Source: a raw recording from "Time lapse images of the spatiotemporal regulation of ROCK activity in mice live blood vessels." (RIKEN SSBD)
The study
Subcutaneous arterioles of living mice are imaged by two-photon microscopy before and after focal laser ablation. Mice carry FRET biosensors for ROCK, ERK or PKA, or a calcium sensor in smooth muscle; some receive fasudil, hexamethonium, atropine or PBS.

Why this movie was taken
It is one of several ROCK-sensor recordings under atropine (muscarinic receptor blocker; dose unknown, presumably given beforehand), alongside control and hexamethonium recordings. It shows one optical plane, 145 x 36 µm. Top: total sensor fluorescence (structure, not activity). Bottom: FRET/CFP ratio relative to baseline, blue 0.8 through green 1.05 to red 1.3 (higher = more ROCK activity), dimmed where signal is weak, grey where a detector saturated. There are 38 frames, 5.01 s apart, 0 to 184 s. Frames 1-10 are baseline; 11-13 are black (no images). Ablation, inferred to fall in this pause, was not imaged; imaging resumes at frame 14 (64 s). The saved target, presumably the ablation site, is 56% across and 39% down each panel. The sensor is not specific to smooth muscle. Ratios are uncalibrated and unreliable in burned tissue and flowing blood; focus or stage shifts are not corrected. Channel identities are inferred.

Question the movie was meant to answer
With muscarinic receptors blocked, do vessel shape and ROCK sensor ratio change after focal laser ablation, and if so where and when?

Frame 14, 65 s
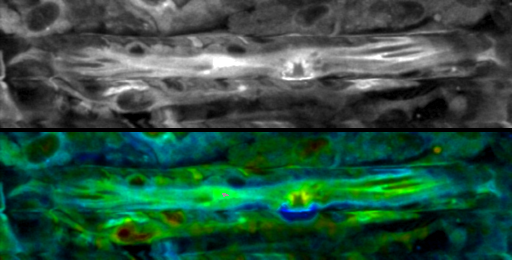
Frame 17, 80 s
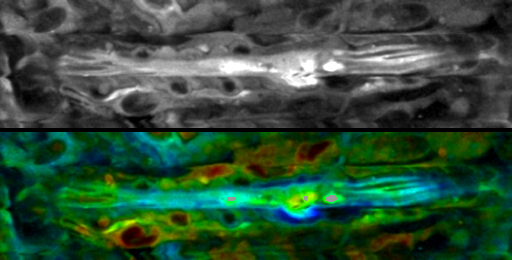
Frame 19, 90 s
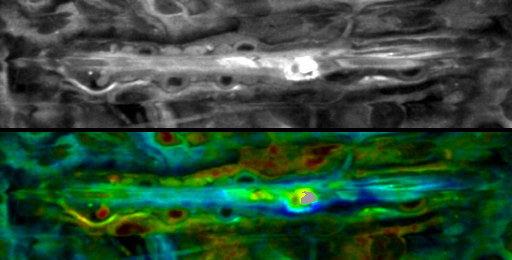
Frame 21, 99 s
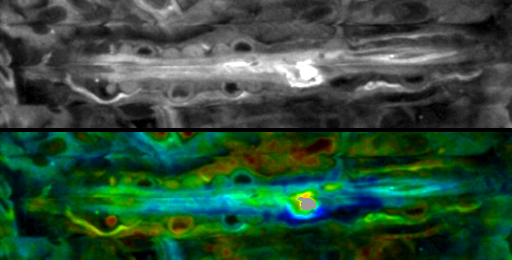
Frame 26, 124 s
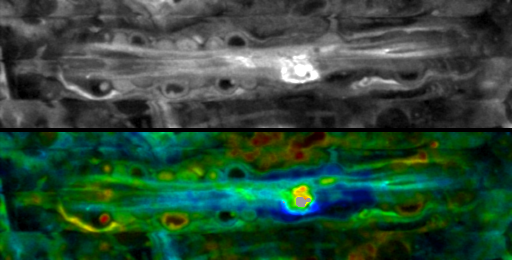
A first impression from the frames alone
A low-ratio zone in the inner band is graded with distance and seems to retreat toward the burn before the lumen reopens. Seen: at 65-85 s the inner band reads below baseline, most strongly near the burn and less at its far end. From about 90-114 s near-baseline ratio appears first far from the burn and extends toward it. The strands loosen from about 109 s and a lumen appears at 129 s, also far end first. The outer wall reads high over the same period, so the two layers move in opposite directions. The notes record the fall and return but not a front. Inference: endothelium may undergo a transient, distance-graded fall in ROCK activity or a pH/sensor effect, and its recovery might precede local relaxation. Alternatives are mixing of layers as folds open, near-saturated signal and local acidification quenching the acceptor.

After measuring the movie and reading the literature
Low sensor zone shrinks toward a vessel burn
After a laser burn squeezed a small artery shut, one side's folded inner wall gave a 5-7% low Rho-kinase sensor reading that returned to normal from its far edge first, but most of the return came in the same frame as reopening, the pattern repeated only in part, and its cause is untested.

The tests that would decide the cause were not possible here: a ROCK-insensitive sensor, a pH readout, a sensor confined to endothelium, and raw channels. What follows is therefore a description with an untested mechanism.

When this arteriole was burned it clamped shut, so its inner lining became a bright, folded band. The first reader saw the ratio in that band fall near the burn and return from the far end before the lumen reopened.

On the reopening side the fall is real. Between about 27 and 50 µm from the burn the band dropped to about 0.93-0.97, against baseline walls of 0.96-1.03 at different positions. It was not deepest beside the burn within the band, and it did not spread outward.

The return is ordered on this side: 47-53 µm at frames 19-20, 44 at 23, 41 at 26, and 38-27 µm together at 27. The order held in 9 of 9 targeted settings, though neighbouring bins are not independent. It failed in a coarser measure (rho 0.29, p 0.48) and became uneven after intensity matching. Only the part beyond 43 µm led reopening, by about 15-22 s; the nearer part had zero lead in all nine settings. There, tissue leaving the single image plane is the simplest cause. Recovery also ran along separate strands, upper before lower.

Does recovery forecast relaxation? Probably not. The low zone shrank, late and with poor order, on this vessel's other side, and on one side of movie 9e; both looked closed by eye, though I did not measure their lumens.

Three of five other movies, 4 of 10 sides, show a partial outer-first return, one of them a control. Only one of those sides is statistically ordered. Movie 7c goes the other way, one 10e side becomes low again, and several sides are saturated. Atropine therefore does not seem required, but one control side cannot establish that.

I favour a burn-centred effect on the sensor's environment mixed with replacement of folded layers. YFP FRET sensors can be pH sensitive, but nothing here measures pH. Purely optical mixing is the main rival. A true brief drop in ROCK activity is possible but less likely; a published ROCK sensor rises with calcium in fibroblasts.

The nearest work I opened reports outgoing calcium waves and constriction after endothelial laser injury. What remains new is a retreating low ROCK-ratio zone. The record has no paper text and I could not find the paper, so whether its authors noticed this is unknown.

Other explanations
1. Purely optical or compositional (strand mixing, single-plane sampling, near-saturation, focus), about 25%. For: ratio jump and band loss in the same frame f27 for <43 µm; strand-wise boundary; brightest patches read higher; right-side dimming precedes recovery; intensity-matched order uneven. Against: 44-53 µm recovers before sustained dimming; no sliding; tissue flat.
2. True endothelial fall in ROCK activity with graded recovery, about 15%. For: an unsaturated 5-7% fall beyond baseline frame SD; outer-first order on the left. Against: no insensitive sensor; layer unknown; only 1 of 10 other sides significant; 7c goes the other way.
3. Recovery drives local relaxation, about 5%. For: lead at >43 µm. Against: zero lead at <43 µm in 9 of 9 settings; recovery without evident reopening on 2 sides (by eye).

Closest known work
Nearest opened: PMC13738708 (abstract and significance only): endothelial laser injury gives vasoconstriction and calcium waves ending about 200 µm away. Same: focal laser injury, distance-limited endothelial response, constriction. Different: calcium, an outgoing wave. Left as new: a low ROCK-ratio zone within about 50 µm that clears outer edge first, on one side of one movie and partly on 4 other sides.
PMC11548655 (opened, passages): a ROCK FRET sensor rises with calcium in fibroblasts; a different sensor and cell, but it would predict a rise, not a fall.
PMC8471286 (opened, passages): YFP FRET sensors are pH sensitive and need a null sensor; different sensor, and there less than 20% of the change was pH.
PMC7383902 (opened, passages): intravital FRET review; passages returned show no ROCK-vasospasm data.
PMC11406265 (not opened): capillary injury constricts upstream vessels over the longer term.

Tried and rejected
Whole-frame phase correlation gave wild late shifts; replaced by bounded NCC. Inner-band sliding: net <1 µm, rejected with the caveat of weak single-frame matches. Global drift: rejected, tissue nearly flat. Fall deepest next to the burn: rejected within the band. Outward-travelling onset: not seen. Lead over opening along the whole length: rejected. Intensity matching: inconclusive.
Projection, averaging and excerpting: it is one optical plane without projection, but a single plane through a folding wall can swap strands and could produce much of this. The processed display (spatial smoothing, hue map clipped at 0.8-1.3, 8-bit, bin medians) cannot move a boundary 16 µm but blurs layers together; raw channels were not available. The fall itself happened across the black, unimaged pause and frame 14-15, so its onset is not fully seen.
Not run: an autocorrelation-aware null for the recovery order, lumen width on the right side and in 9e, hexamethonium movies.

